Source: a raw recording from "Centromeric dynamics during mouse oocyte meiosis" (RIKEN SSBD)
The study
A collection of confocal time-lapses of mouse oocytes in meiosis, concerned with SUMO, PIAS ligases, Sgo2 and PP2A at centromeres, and with centromeric cohesion.

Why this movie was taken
It belongs to a set of oocytes expressing tagged SUMO2 or SUMO3 in conjugatable (gg) or non-conjugatable (ga) form. Going by the folder name, this one expresses SUMO3 ga, presumably for comparison with gg. Green is the tagged SUMO; magenta is not named for this set and is probably H2B-mCherry (chromosomes). Each frame is a maximum projection of 10 planes 2.7 µm apart, so depth is lost. There are 112 frames, about 6.62 min apart, from 0 to 734.3 min; the field is 30 µm, at 0.085 µm per pixel. The meiotic stage at the start is not recorded. This is one of two recordings from the session, probably consecutive parts. Whole-field jumps are probably microscope re-centring. Frames are smoothed, gamma 0.8, with contrast fixed per channel for this movie alone, so a weak channel may show mostly background. Bleaching is uncorrected. Five missing frames are black. The recording was not chosen for what it shows and may be uneventful.

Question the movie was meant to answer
Where is tagged non-conjugatable SUMO3 relative to the magenta-labelled structures, and does its distribution change over time?

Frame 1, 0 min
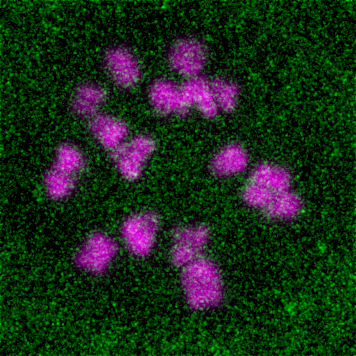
This is a mouse oocyte in meiosis, whose condensed chromosomes (probably marked by H2B-mCherry) lie in cytoplasm containing tagged SUMO3. In meiosis I, 20 bivalents, each a pair of homologues held by chiasmata and cohesin, are gathered by a spindle built without centrosomes. Anaphase I cuts arm cohesin, while Sgo2 and PP2A shield centromeric cohesin so that sister chromatids stay together. SUMO is normally joined to target lysines through its C-terminal diglycine, with ligases such as PIAS promoting the step. The "ga" form should lack that linkage, so it tests whether any local SUMO3 enrichment needs conjugation; it could still bind proteins non-covalently.

The chromosomes are now separate, compact bodies about 3 µm long, some touching or overlapping in projection, loosely ringed around a chromosome-poor centre across roughly 22 µm. That spread fits early prometaphase I, probably soon after nuclear envelope breakdown, before congression; a metaphase II plate would normally be tighter. SUMO3 is weak and diffuse, with no nuclear pool and no convincing centromeric foci. The chromosome region is fainter than the outer cytoplasm, but the chromosomes themselves average about a quarter above the gaps beside them. That slight, broad excess could be non-covalent binding or spill-over from the chromosome marker. Mostly diffuse SUMO3 is what loss of conjugation predicts, but the gg form is needed for comparison.

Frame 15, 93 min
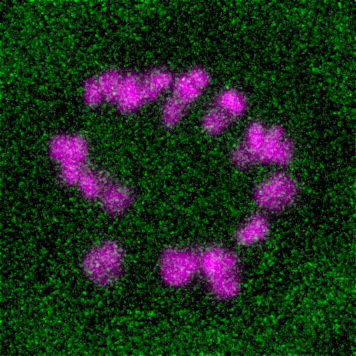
The oocyte's chromosomes have sorted into a hollow, nearly single-file ring about 20 µm across, which supports prometaphase I. For the first hour they only shuffled slowly, several still lying inside the group; between 60 and 79 min those inner chromosomes joined the rim and the centre cleared. At 93 min the ring persists, though a gap has opened on one side.

In other mouse oocyte studies, bivalents move over the surface of the still rounded spindle to the rim of its future equator, forming such a "prometaphase belt" before stable biorientation (PMC12457643). Probably this is that belt seen along the spindle axis, with microtubules filling the centre. The spindle is unlabelled, so a turn of the whole assembly relative to the projection could account for part of the change. Several chromosomes look longer or bent, perhaps bivalents under tension or simply tilted.

SUMO3 stays diffuse, with signal inside the ring too, and shows no convincing focus on any chromosome. The slight excess over chromosomes at the start shrank to about a tenth above nearby cytoplasm by 53 min, before the ring formed, so it did not follow this reorganisation.

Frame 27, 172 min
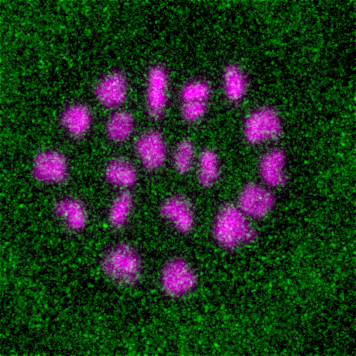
The bivalents have left the prometaphase belt and spread into its hollow centre. The ring was still open at 106 min. By 119 min one chromosome had moved inward from the rim while most others held their places, which argues against a simple turn of the whole assembly. Others followed, most of the filling was done by 146 min, and later changes were mainly small spacing adjustments.

About 20 separate bodies can now be counted, the number expected for intact mouse bivalents, so no homologue separation is evident. The group is still about 20 µm across. In other mouse oocyte studies, belt chromosomes enter the spindle interior as kinetochore attachments mature. Probably this is that step, seen roughly down the spindle axis. Several elongated bodies near the top and centre share an orientation, perhaps bivalents stretched along a tilted axis, but without depth or a spindle marker, plate formation is unproven.

SUMO3 remains diffuse and lower around the chromosomes, with no distinct centromeric foci.

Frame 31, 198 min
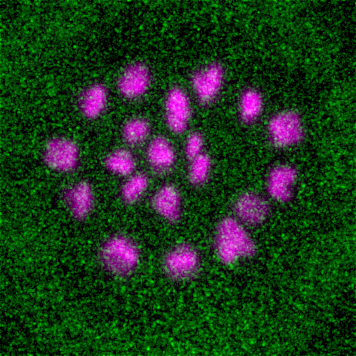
The bivalents are settling into two concentric groups: about eight now form a loose inner cluster, surrounded by an outer ring of about twelve. They barely moved until 179 min. The long bivalent on the upper rim then moved inward, and by 192 min three bivalents on the left of the interior had drawn together. The outer ring kept its width of about 22 µm while chromosome-free space opened to the right of the cluster, so this is not uniform compaction.

Several inner bodies look smaller than the outer ones. In other mouse oocyte studies, shorter chromosomes tend to occupy the inner part of the metaphase plate; this could be that sorting, seen down the spindle axis, although tilt also changes projected size. The long bivalent became shorter and wider, perhaps by turning toward end-on. Still with 20 bodies, the oocyte shows no homologue separation.

SUMO3 remains diffuse, with no persistent chromosomal focus, despite the rearrangement.

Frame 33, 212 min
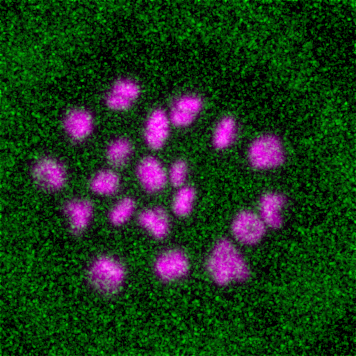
The oocyte is holding its bivalents in the same nested arrangement, which suggests most are now restrained by kinetochore microtubules, with only local adjustment. All 20 bodies can be followed, still about eight inside and twelve outside, and the outer ring remains about 22 µm across. The whole group shifted about 2 µm in 13 min; this may be spindle drift, cell movement or stage drift, and alone is no evidence of spindle migration.

Against that shared motion, a few bivalents moved by roughly 1–1.5 µm: one at the lower rim and two at the upper right came inward, while one at the lower right moved outward against its neighbour. Such small independent shifts fit attachments still balancing pulling forces. Two upper rim bivalents now look two-lobed, perhaps homologues seen side by side as they tilt, but nothing has split.

SUMO3 remains diffuse; isolated bright grains on chromosomes do not persist between frames, so they are not evidence of centromeric recruitment.

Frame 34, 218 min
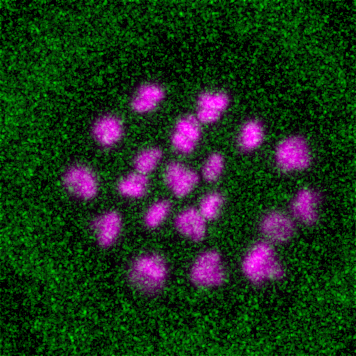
The oocyte's 20 bivalents are moving as one linked assembly, as expected if a shared spindle holds them while kinetochore attachments are still adjusting. The whole group shifted about 2.6 µm in under 7 min, which stage re-centring or cell drift could produce. It also turned about 4° counterclockwise: lower bivalents travelled farther sideways than upper ones, and the left side dropped relative to the right. Probably the spindle or the oocyte rotated slightly.

Beyond that shared motion, most bivalents kept their places to within about 0.5 µm, in the same nested pattern. The smallest inner bivalent moved roughly 0.9 µm away from the neighbour below it, which closed in on the next inner bivalent, and the lower-left rim bivalent came inward by a similar distance. One upper bivalent, elongated before, now looks broader and two-lobed, probably because it tilted and shows its homologues side by side; its lobes remain joined.

SUMO3 remains diffuse, with no centromeric focus.

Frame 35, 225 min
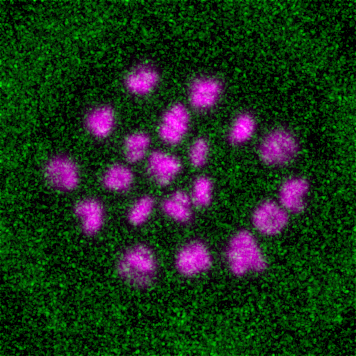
The oocyte keeps its 20 bivalents in the nested arrangement, moving largely as a unit, while individual bivalents still tilt and adjust. The whole group shifted about 1.4 µm, again possibly drift or re-centring. The counterclockwise turn seen over the last interval did not continue, so it was no sustained spindle rotation.

Within the inner cluster, the two neighbouring bivalents on the left moved about 0.7 µm apart and a clear gap opened between them; their earlier contact was therefore probably crowding or overlap in projection, not a physical link. The topmost rim bivalent moved outward by a similar distance. The upper bivalent that looked two-lobed is now a single compact body, and an inner lower one has become notched. This favours bivalents tilting on their kinetochore fibres over homologues beginning to separate, and fits attachments still being balanced before anaphase I.

SUMO3 remains diffuse, with no centromeric focus accompanying these adjustments.

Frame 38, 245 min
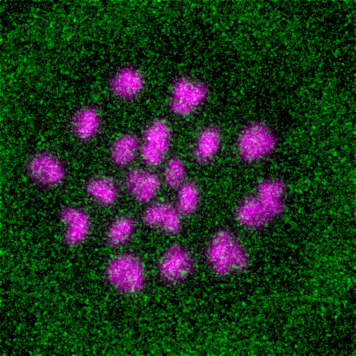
The oocyte's bivalents are still changing places on a structure of constant size, so this is not yet a settled metaphase plate. The group drifted about 1.6 µm but stayed about 22 µm wide, with 20 bodies. Within it, one upper-right bivalent left the outer ring and moved about 1.5 µm inward, mostly by 238 min, so the earlier eight-inside, twelve-outside pattern is not fixed. The smallest inner bivalent closed on the neighbour below it, from roughly 3.3 to 2.4 µm, undoing its separation at 218 min. Such reversals fit kinetochore fibres that keep trading pull, though a slight tilt of the assembly could shift inner bivalents against the rim.

One upper rim bivalent became two-lobed, then three-cornered, and the long inner one gained a waist. Their lobes remain joined, as expected of homologues held by chiasmata while they tilt or come under tension. Two right-hand rim bivalents now touch or overlap in projection.

SUMO3 remains diffuse; the pale grains on chromosomes do not persist as foci.

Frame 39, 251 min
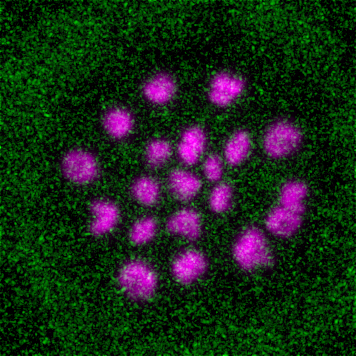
The oocyte's bivalents are still jostling within a largely shared frame, so prometaphase I adjustment continues without homologue separation. All 20 bodies shifted about 2.5 µm in under 7 min, which stage re-centring or cell drift could explain, but not uniformly: the two lowest rim bivalents lagged by about 1.3 µm, while the central and left inner ones went roughly 1 µm farther than the rest. Rotation alone does not explain this pattern; a tilt of the assembly or independent pulling by kinetochore fibres could.

The smallest inner bivalent closed from about 3.7 to 2.7 µm on its upper-right neighbour, while the inner bivalent just below it and the lower inner one separated from 2.6 to 3.8 µm. The three-cornered upper bivalent, the waisted inner one and the two-lobed lower inner one all became more compact, again favouring tilt or changing tension over homologues parting.

SUMO3 remains diffuse and lower around the chromosomes, with no centromeric focus.

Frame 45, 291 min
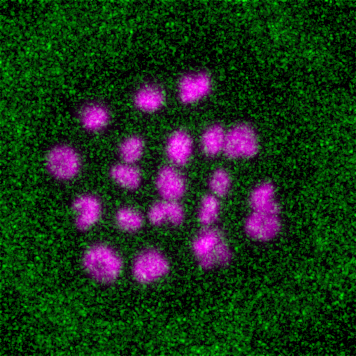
The oocyte is still in prometaphase I: the group has tightened slightly while individual bivalents keep trading neighbours. The outer bivalents now lie about 0.5 µm closer to the group's centre on average, but the inner ones do not, so a few inward moves explain this better than whole-plate compaction. The upper-right rim bivalent closed on its inner neighbour from 3.8 to 2.5 µm by 265 min, and now touches or overlaps it. After 278 min the lower-right one closed on the inner bivalent above it.

Meanwhile the smallest inner bivalent moved away from the central one, from about 2.8 to 4 µm by 265 min, and stayed there. Other moves reversed: the two right-hand rim bivalents parted to 3.5 µm, then met again, so their contact is no lasting link. Such unequal moves suggest kinetochore fibres still balancing their pull, although tilt also contributes.

The lower inner bivalent is two-lobed again, its lobes joined, and all 20 bodies remain. SUMO3 is still diffuse, without centromeric foci.

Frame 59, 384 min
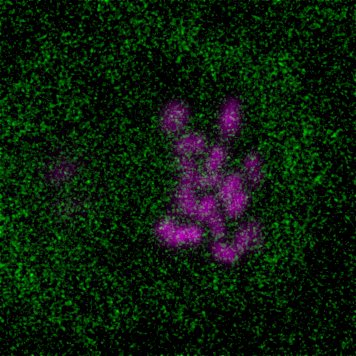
The oocyte has entered anaphase I, separating homologues after hours of adjustment. Through 357 min it kept 20 distinct bivalents in an ordered array that tightened from about 20 to 16 µm across, probably a near-metaphase plate seen face-on. At 370 min that order is gone: many chromosomes lie in short bars or chains and more than 20 lobes seem present, as expected when separase cuts arm cohesin and homologues begin to part, although overlap makes counting unsafe.

By 377 min a clear gap divides the chromosomes into two groups whose centres lie about 13 µm apart. One holds somewhat less than half of the chromosome signal; the other is more scattered, and one elongated body still points from the smaller group into the gap. The visible split therefore took less than 20 min. A plate seen face-on would part along the line of sight, so this sideways separation means that the spindle also turned, or was already tilted.

At 384 min one group remains as a band about 9 by 14 µm, while the other has dwindled to faint patches roughly 12 µm away. Both markers dimmed together, so the second group has probably left the imaged planes.

SUMO3 stays diffuse through the separation, with no focus on either group or in the gap; its fall at 384 min fits the same depth change, not SUMO3 loss.

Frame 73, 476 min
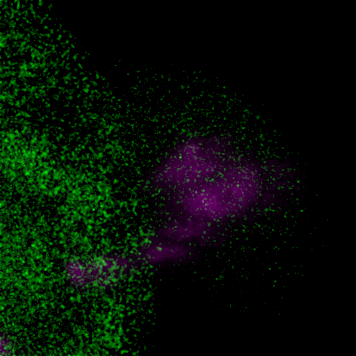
The oocyte is probably extruding its first polar body, which takes one of the two chromosome sets parted by 377 min, though segregation looks untidy. Within the set still in view, a row of chromosomes pulled away from the main mass, the gap between their centres growing from about 10 to 16 µm between 397 and 417 min, before most left the field. The oocyte's edge came into view by 443 min; by 476 min a faint, rounded dome projects beyond it, holding most of the visible chromatin. In other mouse oocytes, the spindle is driven into the cortex after anaphase onset and makes it protrude (PMC6168559), which would fit this dome.

Several chromosomes are not in that mass: isolated bodies lay in or near the oocyte cytoplasm at 443 and 463 min, and now a chain trails from the dome back into it. These could be lagging chromosomes, but the chromatin is hazy, probably from lying outside the imaged planes, so neither counting nor proof of missegregation is possible.

SUMO3 nearly vanished from the whole field at 390–437 min, which suggests imaged planes close to or beyond the cell surface, not loss of protein. It now fills the oocyte but is sparse in the dome, perhaps because of depth, and shows no clear chromosomal enrichment. One bright cytoplasmic spot at 417–430 min lay away from chromosomes.

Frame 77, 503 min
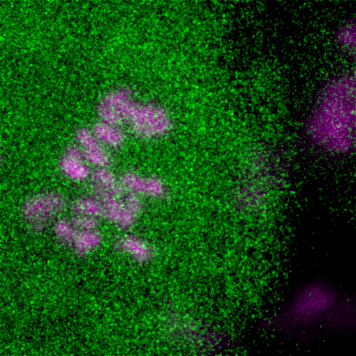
The oocyte now shows both products of anaphase I, which strongly supports first polar body formation. From 490 min, as the field and probably the focus shifted, a set of sharp chromosomes entered view inside the cytoplasm. By 503 min it lies about 20 µm from the polar body's chromatin, so the dome held only part of the genome. This is presumably the set that left the imaged planes after the split at 377 min.

The oocyte's chromosomes were clumped at 496 min but now form a loose, curved group of perhaps 15 or more bodies, several short and two-lobed. These are probably dyads, with sisters still joined at centromeres, beginning to arrange for meiosis II; a tilt of the group could also spread them in projection. The polar body's chromatin looks merged and hazy, partly from depth.

Segregation still looks untidy: the trailing chain is no longer visibly continuous, leaving faint chromatin near the cortex, and a second hazy mass lies outside the oocyte about 16 µm from the main one, perhaps the row that broke away earlier.

SUMO3 remains diffuse, without centromeric foci, and dimmer in the polar body than in the oocyte. The oocyte's cytoplasm is now roughly one and a half times as bright as at 377 min, when the chromosomes were about as sharp, so better focus alone does not explain it; accumulation or a shallower position could.

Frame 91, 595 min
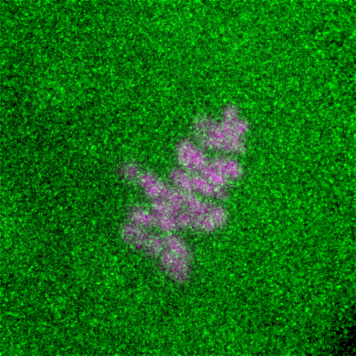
The oocyte is probably assembling its meiosis II spindle, with dyads moving from a loose prometaphase II group toward a plate seen obliquely. They first opened out: by 549 min roughly 18–20 bodies lay scattered over about 12 by 15 µm, near the 20 dyads expected, and their summed chromosome signal is a little over half that of the 20 bivalents at 344 min. This weakens the case for gross missegregation, though lobes and overlap make the count approximate. A gap still lay within the group at 562 min. By 595 min it had closed and the chromosomes formed an oblique band about 15 µm long, many of them elongated across it, as expected if sister kinetochores are being pulled toward opposite poles. A turning spindle could also narrow the group.

Alignment looks incomplete: a chain or long chromosome has projected from one side since at least 549 min, and a cluster caps one end. Sisters have not visibly separated.

The polar body and the faint cortical chromatin left the field as the oocyte shifted, so their fate is unknown. SUMO3 remains diffuse, without centromeric foci, through this new alignment, but its cytoplasmic signal is now about twice that before anaphase I.

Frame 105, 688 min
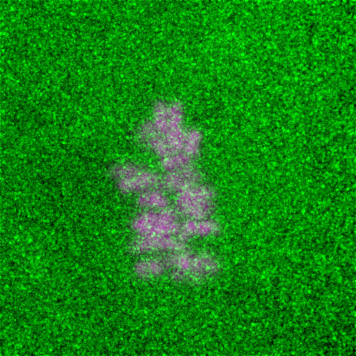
The oocyte is holding its dyads in a persistent but uneven metaphase II-like array, while the spindle or the whole oocyte has turned. The band stays about 15 µm long, and it and the chromosomes' long axes rotated together counterclockwise by roughly 30°, mostly between 635 and 675 min. That shared turn suggests a linked assembly rather than chromosomes realigning one by one.

Alignment did not improve steadily. At 609–628 min several bodies lay off the band on one side and gaps set apart clusters at both ends, and by 642 min the band had closed up. At 662–668 min a two-lobed body, probably a dyad, stood clear of that same side, joined at 668 min by a compact one near the band's end; by 675–688 min both touched or overlapped the band again. Such excursions fit attachments still being corrected, though tilt could exaggerate them. At 688 min the lower half looks like two columns, centres about 3–4 µm apart. This could be dyads under tension, tilted, or beginning to part, but the band is no wider than before and its upper half remains one clump, so anaphase II is not shown. Mouse oocytes normally arrest at metaphase II.

SUMO3 remains diffuse, its cytoplasmic signal still creeping up; pale grains over the hazier chromosomes do not persist as centromeric foci.

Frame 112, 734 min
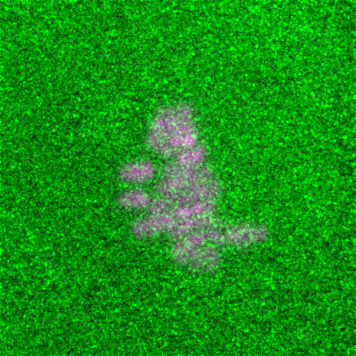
The oocyte is probably still in a metaphase II-like state, with most dyads held at the plate while a few fail to stay there. The two columns seen at 688 min had merged by 695–701 min, and the main band remains single and about 14–15 µm long. This weakens the idea that sisters were parting in anaphase II; tilt or local shifts explain the columns better.

Alignment then loosened on both sides. One chromosome left the lower right of the band after 714 min, stood clear of it by 728 min, and at 734 min appears as a longer body touching it again, its far tip about 6 µm from the band's axis. Two compact bodies now sit about 4 µm off the opposite side, where a single one stood off at 701–708 min. These could be dyads with unbalanced attachments or prematurely separated sisters; overlap and the lack of a centromere marker prevent a choice.

SUMO3 stays diffuse to the end, its signal over chromosomes equal to that beside them although the cytoplasm keeps brightening. No centromeric focus persisted through any stage. In one gg oocyte from the same session, by contrast, bright SUMO3 foci covered the chromosomes late in the recording, after they had divided, which supports enrichment requiring conjugation.

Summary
Meiosis I separates homologues held by chiasmata and arm cohesin; meiosis II keeps sister chromatids paired at centromeres until fertilisation. This oocyte probably began in early prometaphase I, with bivalents loosely ringed at 0 min. By 79–93 min they formed a hollow ring resembling the prometaphase belt. They filled its centre by 146 min, then adjusted for hours as 20 intact bodies in nested groups (212 and 251 min), probably a plate-like array seen down an unlabelled spindle's axis. That order broke down between 357 and 370 min, and at 377 min two chromosome groups lay about 13 µm apart: anaphase I. The set that stayed in view then came apart further (397–417 min), and by 476 min a dome held hazy chromatin trailing back toward the oocyte; at 503 min a second set inside the oocyte supported first polar body formation. Probable dyads scattered by 549 min, then formed an oblique metaphase II-like band by 595 min. The band persisted to 734 min, with some chromosomes leaving and rejoining it; anaphase II was not shown.

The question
Largely answered. SUMO3 ga is diffuse in the cytoplasm, somewhat lower around the meiosis I chromosomes (0, 212 and 251 min), and forms no persistent centromeric focus. At 0 min it is about a quarter higher over chromosomes than right beside them; this slight, broad excess falls to about a tenth by 53 min and is absent at 377 and 734 min. A similar early excess in gg and SUMO2 ga oocytes suggests that it does not need conjugation. SUMO3 does not visibly redistribute with belt formation, homologue separation or the later band, but its overall level rises: at 734 min the cytoplasm is nearly three times as bright as in meiosis I. The polar body stays dimmer than the oocyte, perhaps because of depth. In one gg oocyte, chromosomes became about twice as bright as their surroundings after division, with clear foci, so such enrichment would have been seen here. Weaker enrichment cannot be excluded, and one oocyte of each kind is not a test.

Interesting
1. Smaller bivalents mostly sit inside larger ones (212 and 251 min); inner ones average about 5.3 µm² in projection and outer ones 6.8 µm². Chromosome length may set radial position, perhaps through outward forces on arms. Alternatively, inner bivalents may only look smaller end-on because they stretch along the spindle earlier, as in other mouse oocytes (PMC12457643). Measure three-dimensional volumes with a spindle marker, then disrupt chromokinesins.

2. Chromatin trails from the dome at 476 min, lies outside the oocyte in two masses at 503 min, and chromosomes stand off the band at 668 and 734 min. Late-resolving homologues or unstable attachments could explain this, but missegregation is unproven: the oocyte keeps roughly half the chromosome signal, as expected. Expression or light damage could contribute. Track kinetochores in three dimensions in ga, gg, uninjected and low-light oocytes, and count chromosomes in final spreads.

3. SUMO3 signal rises after anaphase I and keeps rising from 523 to 734 min while total chromosome signal holds steady. That chromosome signal is about half its meiosis I value, which losing one set explains, so detection did not obviously improve. Continued translation of injected mRNA is plausible, if mRNA was used. A SUMO2 ga oocyte fell before its division and rose after it, so depth or altered turnover could also contribute. My confidence in a true rise is moderate. Image whole oocytes with a reference dye, and block translation.

